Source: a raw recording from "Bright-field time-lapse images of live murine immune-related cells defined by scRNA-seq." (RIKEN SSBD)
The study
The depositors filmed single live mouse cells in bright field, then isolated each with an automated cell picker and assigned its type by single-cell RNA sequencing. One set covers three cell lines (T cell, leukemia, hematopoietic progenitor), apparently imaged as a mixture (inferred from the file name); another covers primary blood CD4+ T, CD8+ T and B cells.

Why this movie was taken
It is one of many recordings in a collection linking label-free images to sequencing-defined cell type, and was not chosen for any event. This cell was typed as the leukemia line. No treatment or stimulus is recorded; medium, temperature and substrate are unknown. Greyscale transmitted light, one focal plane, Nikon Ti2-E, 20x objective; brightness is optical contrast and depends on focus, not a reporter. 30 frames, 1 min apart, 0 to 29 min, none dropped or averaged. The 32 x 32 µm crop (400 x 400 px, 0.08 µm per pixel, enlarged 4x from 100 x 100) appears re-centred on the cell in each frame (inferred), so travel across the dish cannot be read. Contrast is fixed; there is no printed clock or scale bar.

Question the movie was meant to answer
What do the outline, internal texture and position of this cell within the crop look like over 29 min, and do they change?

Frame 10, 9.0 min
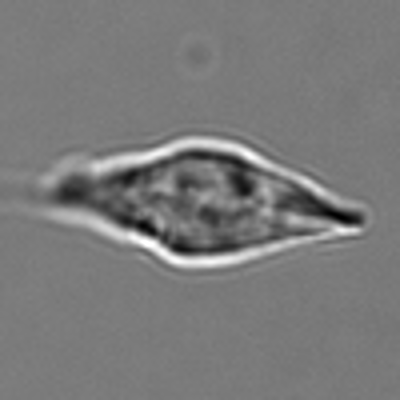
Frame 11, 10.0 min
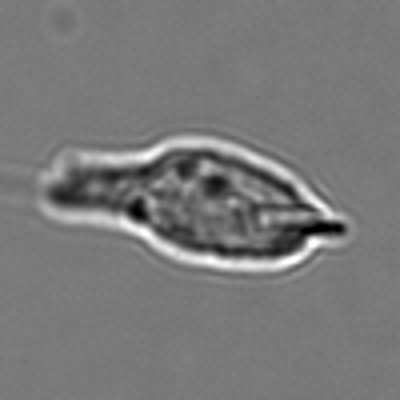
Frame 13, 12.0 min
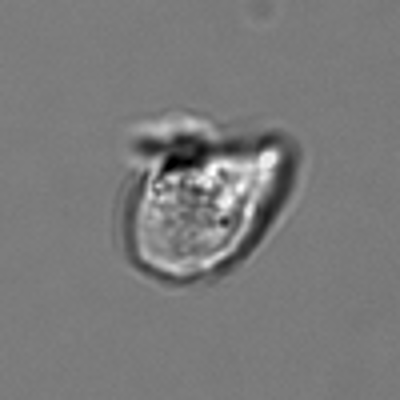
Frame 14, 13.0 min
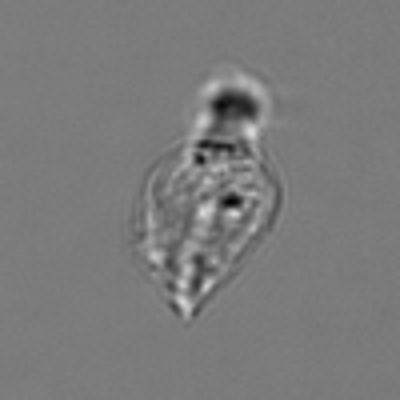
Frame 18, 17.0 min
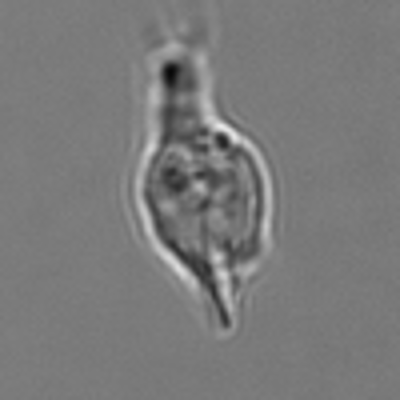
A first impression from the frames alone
Fine threads cross the stalk's end along the old run axis after the cell has turned by about 90°. At 14 min, and more weakly at 13 min, faint streaks leave both sides of the stalk's end roughly at right angles to the new body axis, so roughly parallel to the first run. At 12 min the blurred rear lobe is also stretched along that old axis. The notes reported no clear thread here. Inference: these may be remnants of the first run's tail or retraction fibres. They would tie the turned cell to the old track and suggest that the body swung about a tethered rear instead of repolarising freely. This would favour one cell across the first jump and make the rear anchor the pivot that allows a new direction.

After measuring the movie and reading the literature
Brief side threads on a turning cell's rear
Just after this mouse leukemia cell's body axis turned by about 80 degrees, faint thread-like streaks stick out sideways from its rear in two one-minute frames, but the longer one points away from where the old tail had trailed, so they do not show that the cell swung round a tied-down tail.

The test that the pivot idea needs, the rear's position on the dish, cannot be run: the crop follows the cell and debris floats. What can be tested speaks mostly against it.

A leukemia cell runs with a tail behind it, then within a few minutes its body axis points about 80 degrees away (171 deg at 11 min, 91 deg at 14 min). Side streaks are present on both sides of its rear in 1 of 30 frames (14 min) and on the right only in one more (13 min). At 14 min the right streak reaches about 7 um from the knob centre and the left about 4 um; the right is about nine background standard deviations deep, and both pass the 1% level of empty background. A second detector agrees. At 12 min the cell is at another focus and no thread can be separated from its edge. At 15 min nothing is detected.

The direction is roughly as first described: within 0-16 degrees of the late first-run tail. But that tail trailed to the left. A remnant should be on the left, yet the right streak comes first and is stronger. The left streak at 14 min does lie on the tail's side, and a wisp at 23 min again lies near the old tail's image direction (168 deg), so the idea is weakened rather than excluded.

The ordinary reading is that this rear carries short-lived threads in changing directions. Threads trail backwards at 16-19 min, and pieces 60 degrees or more off the rear axis return at 16, 23 and 29 min. This support is limited: those pieces are shorter, unpaired and partly near fringes, and wisps at 20-22 min proved to point mainly backwards. The 14 min pair stays unique. The right streak may therefore be a fibre left where the old front or body had adhered.

Could processing produce it? Fourfold bicubic enlargement and defocus broaden the streaks but would not create a pair at two angles in one frame; the 25-29 min average of a similar knob lacks it. No frames were averaged in the file. The excerpted crop could hide a change of cell, and the streaks do not exclude it.

In other movies, rear threads appear in 1 of 5, paired side streaks in 0 of 5, and 2 of 5 show rear reorientation without visible threads (by eye).

Attached rear tails and uropod anchoring are known (PMC2808253, PMC2276041), as are retraction fibres in turning cells (PMC7617726). The record is silent. Seen: streaks, angles, times. Untested: membrane nature, anchoring, mechanism. Nothing here extends beyond one turn of one cell.

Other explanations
(1) Retraction fibres left along the first run's footprint, without a shown pivot (about 25%). For: near-parallel to the old axis; the right streak lies on the side of the old front and body; the pair is unique to just after the turn. Against: gone at 15 min; dish position unreadable. (2) Original version, remnants of the old tail tethering and pivoting the cell (about 8%). Against: the first-run tail trailed LEFT (tail or thread peaks at 160-184 deg), yet the right streak is detected first and is longer; no streak at 15 min. For: the left streak at 14 min is on the tail's side, and wisps at 20-23 min lie at 126-168 deg in the image, the last close to the old tail's direction. (3) Defocus fringe of the knob (about 5%). Against: no pair at 25-29 min beside a similar blurred knob; two narrow angles, not a ring. For: focus changes at 12 min. (4) Another cell after 11 min (about 4%): frame correlation -0.07 at 12 min, crop gives no continuity; similar rear knob and size argue against.

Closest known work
Nearest: PMC2808253 (opened): T cells have a stable uropod that can dictate the migration axis; with ROCK inhibition it becomes a long tail attached to the substratum while the body moves on. Same: attached rear tail. Differs: drug-treated, no side threads after a turn. PMC2276041 (passages read): the T-cell uropod transiently anchors the cell in collagen. Differs: 3D, no side threads or pivot turn. PMC7617726 (passages read): retraction fibres are substrate-anchored branched tubes; citing another study, cells make fewer migrasomes when turning because a narrower rear leaves fewer fibres. Differs: no fibres across a new axis in the passages read. PMC9786993 (passages read): fibres and migrasomes trail behind migrating cells. PMC10431918 (passages read): delayed uropod detachment in neutrophils. Left as new: only one example of side streaks on the rear just after a turn, of unproved nature.

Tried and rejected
Tests that the pivot claim needs and that cannot be run: dish-fixed rear position (the crop follows the cell, debris floats), membrane label, contact imaging, sampling faster than 1 min. A high-gain view clipped the background. The first lateral score picks up the cell edge at several later times (19, 21-23 and 26 min). A whole-movie detector was then run: it corrected my earlier statement that side wisps recur at 20-23, 26 and 29 min. It finds nothing at 26 min, where a short hook is visible by eye inside or near the halo, so it misses some hooks; it also fires on fringes. Including 12 min in the aligned average mixes in the defocused body edge and creates a thread-like bar. Mask area varies with focus and was not used for identity. The last literature search was refused at the limit.

